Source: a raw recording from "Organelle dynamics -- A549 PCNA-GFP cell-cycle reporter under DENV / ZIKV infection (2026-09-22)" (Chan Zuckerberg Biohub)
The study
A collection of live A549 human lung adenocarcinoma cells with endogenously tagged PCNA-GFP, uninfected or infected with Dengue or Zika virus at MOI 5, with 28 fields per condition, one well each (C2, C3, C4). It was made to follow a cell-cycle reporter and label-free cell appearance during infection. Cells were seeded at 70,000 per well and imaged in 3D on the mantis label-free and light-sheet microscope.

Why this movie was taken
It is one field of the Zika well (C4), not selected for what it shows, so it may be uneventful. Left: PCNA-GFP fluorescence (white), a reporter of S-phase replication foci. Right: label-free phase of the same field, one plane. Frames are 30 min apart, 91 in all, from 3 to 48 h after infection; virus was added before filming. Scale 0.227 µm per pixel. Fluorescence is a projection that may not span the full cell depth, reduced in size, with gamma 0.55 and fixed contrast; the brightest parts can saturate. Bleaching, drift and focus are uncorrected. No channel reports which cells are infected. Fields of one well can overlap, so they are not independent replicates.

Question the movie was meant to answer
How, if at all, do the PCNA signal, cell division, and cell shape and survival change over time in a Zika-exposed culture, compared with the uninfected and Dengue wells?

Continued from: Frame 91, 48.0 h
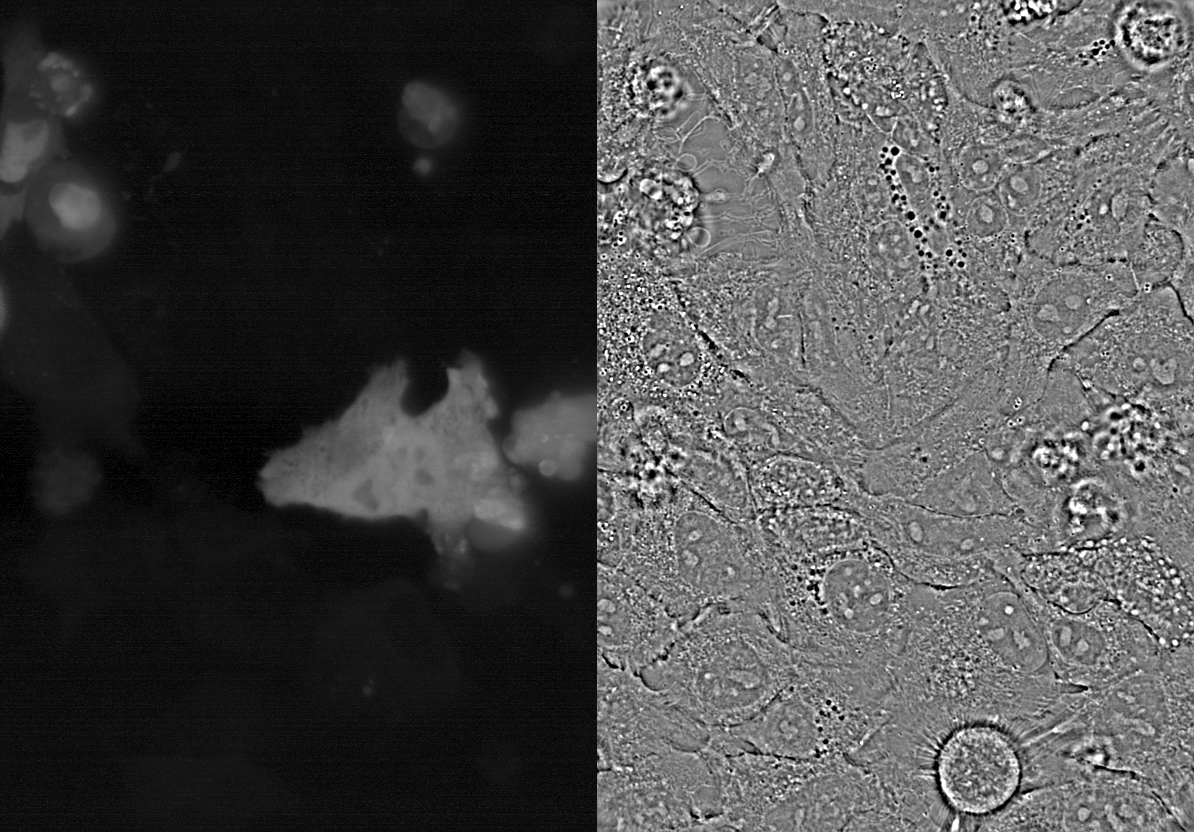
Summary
PCNA clamps polymerase to replicating DNA, so its nuclear pattern follows S phase and its dispersal marks mitosis. Early on, these cells cycled normally. One labelled cell divided at 5.0 to 5.5 h; another lost its replication foci near 9.0 h and divided by 11.0 h, and both pairs of daughters rebuilt PCNA-rich nuclei within about an hour. Three probably binucleate cells entered S phase between about 17 and 21.5 h. The lowest finished at 31.0 h, formed a single plate at 32.5 h and divided by 33.5 h, but its daughters soon blebbed and stayed compact, probably dying. The uppermost shed its foci by 35.5 h and divided by 37.5 h; its daughters survived, perhaps merged. The middle one still had foci at 41.5 h and collapsed by 42.0 h. A labelled cell at the left edge, in S phase from at least 27.0 h, died at 36.5 h. The known daughters showed no recognised S phase while they could be followed, one for about 41 h. Probable deaths were isolated until about 30 h, then clustered from 35 h, including a vacuolated cell at 46.5 to 48.0 h. Unlabelled neighbours kept dividing and closed most gaps.

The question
The movie answers this partly for change over time and not by itself for a Zika effect. Replication foci (to 41.5 h) and divisions (5.0 to 5.5, 10.5 to 11.0, 26.5 to 27.0, 33.0 to 33.5, 44.5 and 46.0 to 46.5 h) exclude a complete culture-wide block. Slower S phase is not supported: it took about 14 and 15 h in the two binucleate cells that completed it, against roughly 12.5 to 19 h for eleven complete S phases in three uninfected fields. Long focus-free spells also occur uninfected, up to about 40 h in one field. No foci are evident at 48.0 h, but few labelled cells remain and the late S-phase share overlaps between conditions.

Blebbed, shrunken or vacuolated cells become commoner late (35 to 37, 42 to 43 and 46.5 to 48 h). An automated count of rough, compact bodies, which also catches mitotic cells, rises strongly in a second Zika field and a Dengue field, less here and least in uninfected fields, though one of those overlaps this field. That fits late virus-induced death, but there is one well per condition, infection is unmarked, and crowding, light damage or abnormal ploidy could contribute. In other work wild-type A549 cells at low virus dose were protected from Zika apoptosis by RIG-I signalling [PMC7349056], so death here should not be assumed viral.

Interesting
Paired nuclei started S phase within about half an hour to an hour of each other, but one pair finished half an hour apart. Shared cytoplasm probably synchronises initiation while each genome finishes independently. Only the cell that died in S phase, after more than 20 h, slightly exceeded the uninfected range, so replication stress there is a guess from one cell. A membrane marker, EdU pulses and γH2AX staining would test both.

This lineage kept abundant cytoplasmic PCNA for hours after mitosis, unlike other labelled cells in this field. Leaky envelopes, weak import or excess reporter could explain it. The pattern is clear, the cause unknown. A nuclear-import reporter, lamin staining and PCNA-GFP quantification would separate these.

A labelled cell overlain by its apoptotic sister from about 32 h vacuolated from 39 h, then died. Corpse uptake may have overloaded its endolysosomes, or Zika may have swollen its ER; this is a guess from one cell. ER and LAMP1 markers, viral-antigen staining and blocked engulfment would discriminate.

